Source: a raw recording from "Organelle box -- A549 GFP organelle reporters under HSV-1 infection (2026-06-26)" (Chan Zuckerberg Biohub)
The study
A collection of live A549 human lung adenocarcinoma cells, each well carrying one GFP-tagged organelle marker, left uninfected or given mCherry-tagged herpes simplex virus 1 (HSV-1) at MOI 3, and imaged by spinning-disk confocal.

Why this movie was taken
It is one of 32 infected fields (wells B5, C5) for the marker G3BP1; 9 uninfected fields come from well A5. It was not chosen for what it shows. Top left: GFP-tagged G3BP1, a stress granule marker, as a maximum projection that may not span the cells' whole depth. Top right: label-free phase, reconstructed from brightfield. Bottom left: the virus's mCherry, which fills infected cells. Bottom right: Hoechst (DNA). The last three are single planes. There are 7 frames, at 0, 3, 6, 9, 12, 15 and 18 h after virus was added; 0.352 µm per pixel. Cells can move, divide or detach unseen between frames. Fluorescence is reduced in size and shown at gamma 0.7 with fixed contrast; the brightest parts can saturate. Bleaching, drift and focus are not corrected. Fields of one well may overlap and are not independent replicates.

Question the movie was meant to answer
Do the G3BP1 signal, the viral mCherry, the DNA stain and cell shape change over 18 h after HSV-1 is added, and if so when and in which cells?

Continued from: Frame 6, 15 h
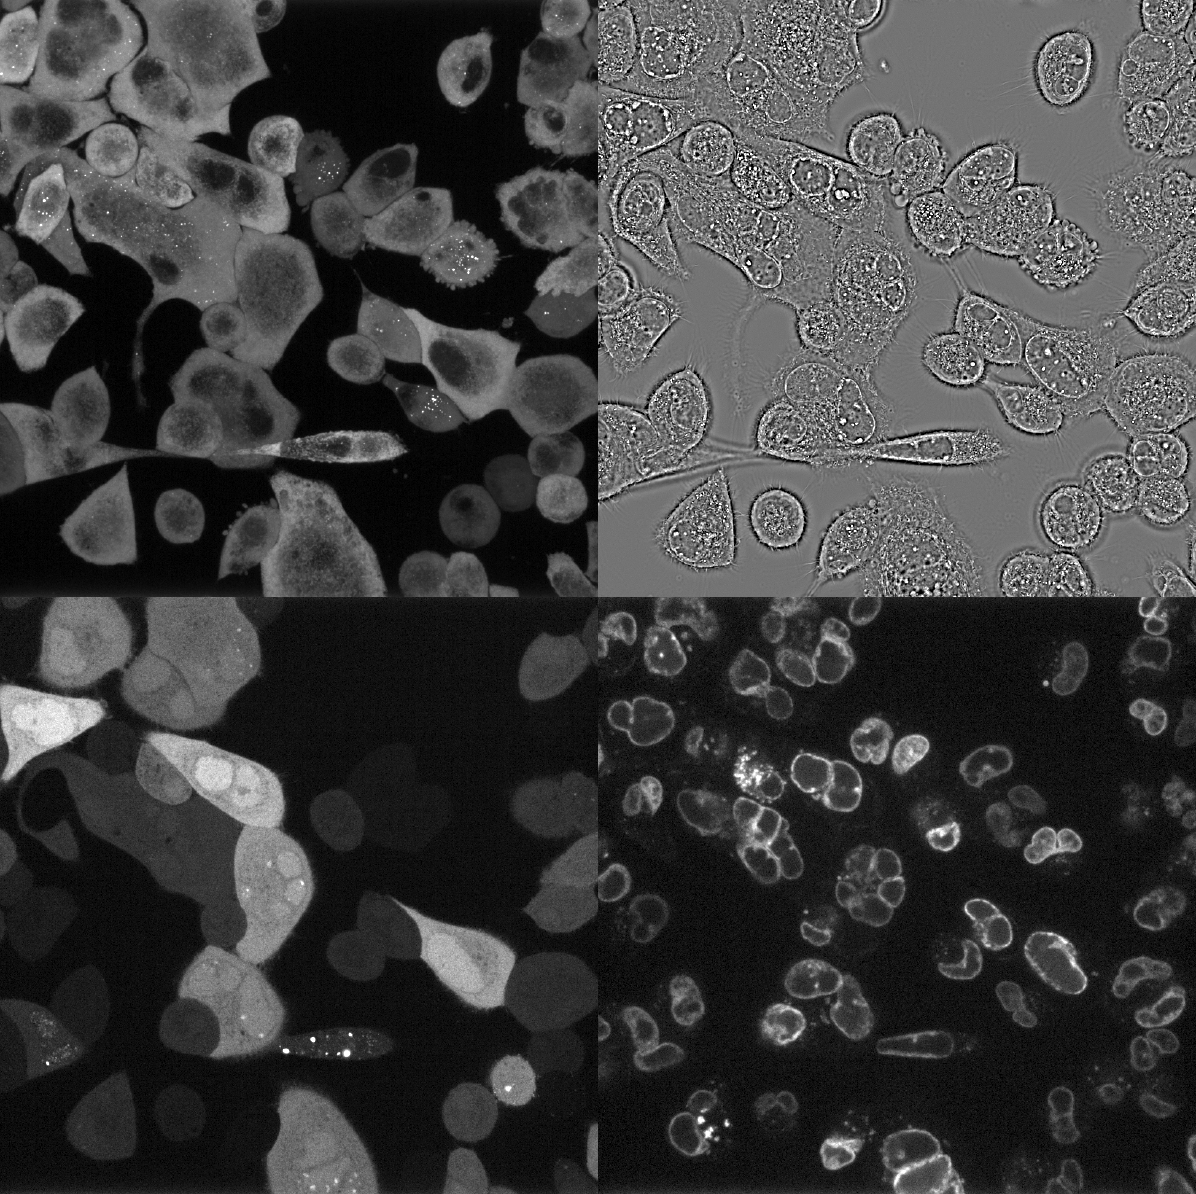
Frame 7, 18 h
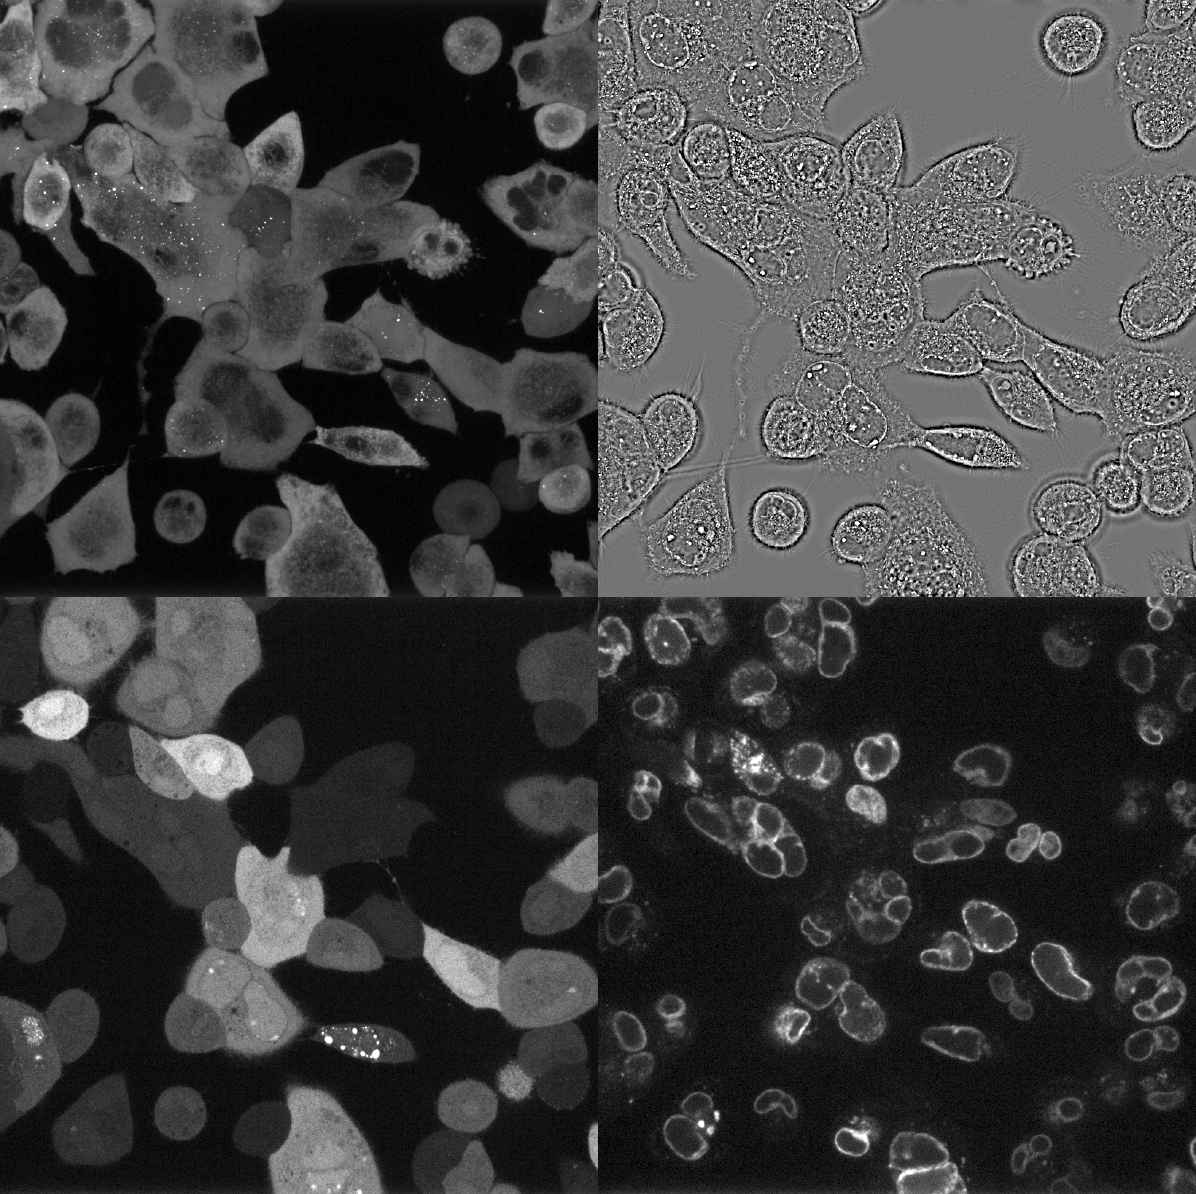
Viral gene expression keeps spreading at 18 h, leaving few cells without mCherry, while the three most strongly infected cells contract and lose their ordered G3BP1. The brightest triangular cell has probably drawn in to a small oval of about half its former area, the long tapered cell has shortened to a rounded body, and the bright partner of the adjoining pair has narrowed. In all three, cytoplasmic G3BP1 is weak and the nuclei, well under half as bright as the cytoplasm at 12 h, now nearly match it. Nuclear entry, which I discounted at 9 h, or a failing nuclear barrier could do this, together with loss of the protein; drawing in alone should concentrate it. One small bright round cell has instead shrunk and become dim and granular, suggesting degeneration or leakage. Hollow, rimmed nuclei now form about three-quarters of those in view, but some infected cells spread or lengthen, so rounding is not a one-way outcome.

G3BP1 puncta increase modestly in the multinucleate, faintly positive cell, consistent with continuing translational stress. The dim partner of the pair keeps a few, and the blebbing cell, still without mCherry, has fewer.

The spindle-shaped cell's mCherry bodies enlarge without matching G3BP1 foci, supporting lysosomes or aggregates over stress granules. Overall, granules stay limited and heterogeneous, mostly outside the brightest cells.

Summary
HSV-1 turns each nucleus into a viral replication site while the host's eIF2α kinases can halt translation, a state G3BP1 reports by condensing into stress granules. At 0 and 3 h the A549 cells formed a nearly closed sheet with diffuse G3BP1 and no mCherry. By 6 h many cells had retracted or rounded, and mCherry was barely detectable in about three. By 9 h about a dozen cells expressed it, and many of their nuclei had DNA rims around emptier centres, probably because replication compartments displaced host chromatin. From 12 to 18 h mCherry brightened and spread at staggered times to most cells, and hollow nuclei rose from about a third to three-quarters. G3BP1 puncta appeared in a few cells at 6 h and more at 9 h, then faded in some and multiplied in others. Most strongly expressing cells kept G3BP1 diffuse, probably because viral proteins such as ICP34.5, Us11 and vhs suppress granules [PMC4810271]. At 18 h the three brightest cells had contracted and no longer excluded G3BP1 from their nuclei.

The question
Largely yes. mCherry goes from faint at 6 h to nearly every cell at 18 h. DNA becomes rimmed in a few nuclei at 6 h (about 6%), then 24% at 9 h and 75% at 18 h. Shape changes clearly by 6 h, including in cells without detectable mCherry. G3BP1 forms puncta in a minority, mostly cells with little or no mCherry, and its median level in cells falls by about a third. Two other infected fields, one from this well and one from another, change in the same way. In three uninfected fields imaged alike, cells stay mostly flat, spread and divide, nuclei stay filled, puncta do not rise and G3BP1 barely dims, so bleaching or imaging stress does not explain these changes. Those fields began sparser and share one well, frames are 3 h apart and cells are hard to track, so exact onset, granule identity and the cause of the G3BP1 loss remain open.

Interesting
1. G3BP1 puncta and strong mCherry rarely share a cell, and puncta can fade. One blebbing cell with puncta never shows mCherry, yet its DNA becomes rimmed. Arrested translation may limit viral expression, or viral antagonists may dissolve granules; granules also vary over time in other live HSV-1 imaging [PMC13431489]. The pattern is fairly certain, the cause uncertain. Test with eIF4G or poly(A) RNA co-staining, puromycin labelling, PKR knockout and ICP34.5 or vhs mutants.

2. Two nuclei in one bright cell are out of step. One has a paler DNA centre at 6 h while its sister is filled, and by 12 and 15 h, when both are hollow, that first nucleus appears to hold more mCherry. Replication compartments may mature independently in a shared cytoplasm, or the single plane may cut the nuclei at different heights. Low to moderate confidence. Test with ICP8 staining or EdC labelling in full z-stacks.

3. mCherry gathers into fine specks at 12 h in a dim, spindle-shaped cell and into growing bodies by 18 h, without matching G3BP1 foci; several brighter cells have similar bodies. Cells may be sending reporter or captured debris to lysosomes, where mCherry resists degradation. The bodies are clear, their identity is not. Test with LAMP1 or LC3 imaging and bafilomycin.

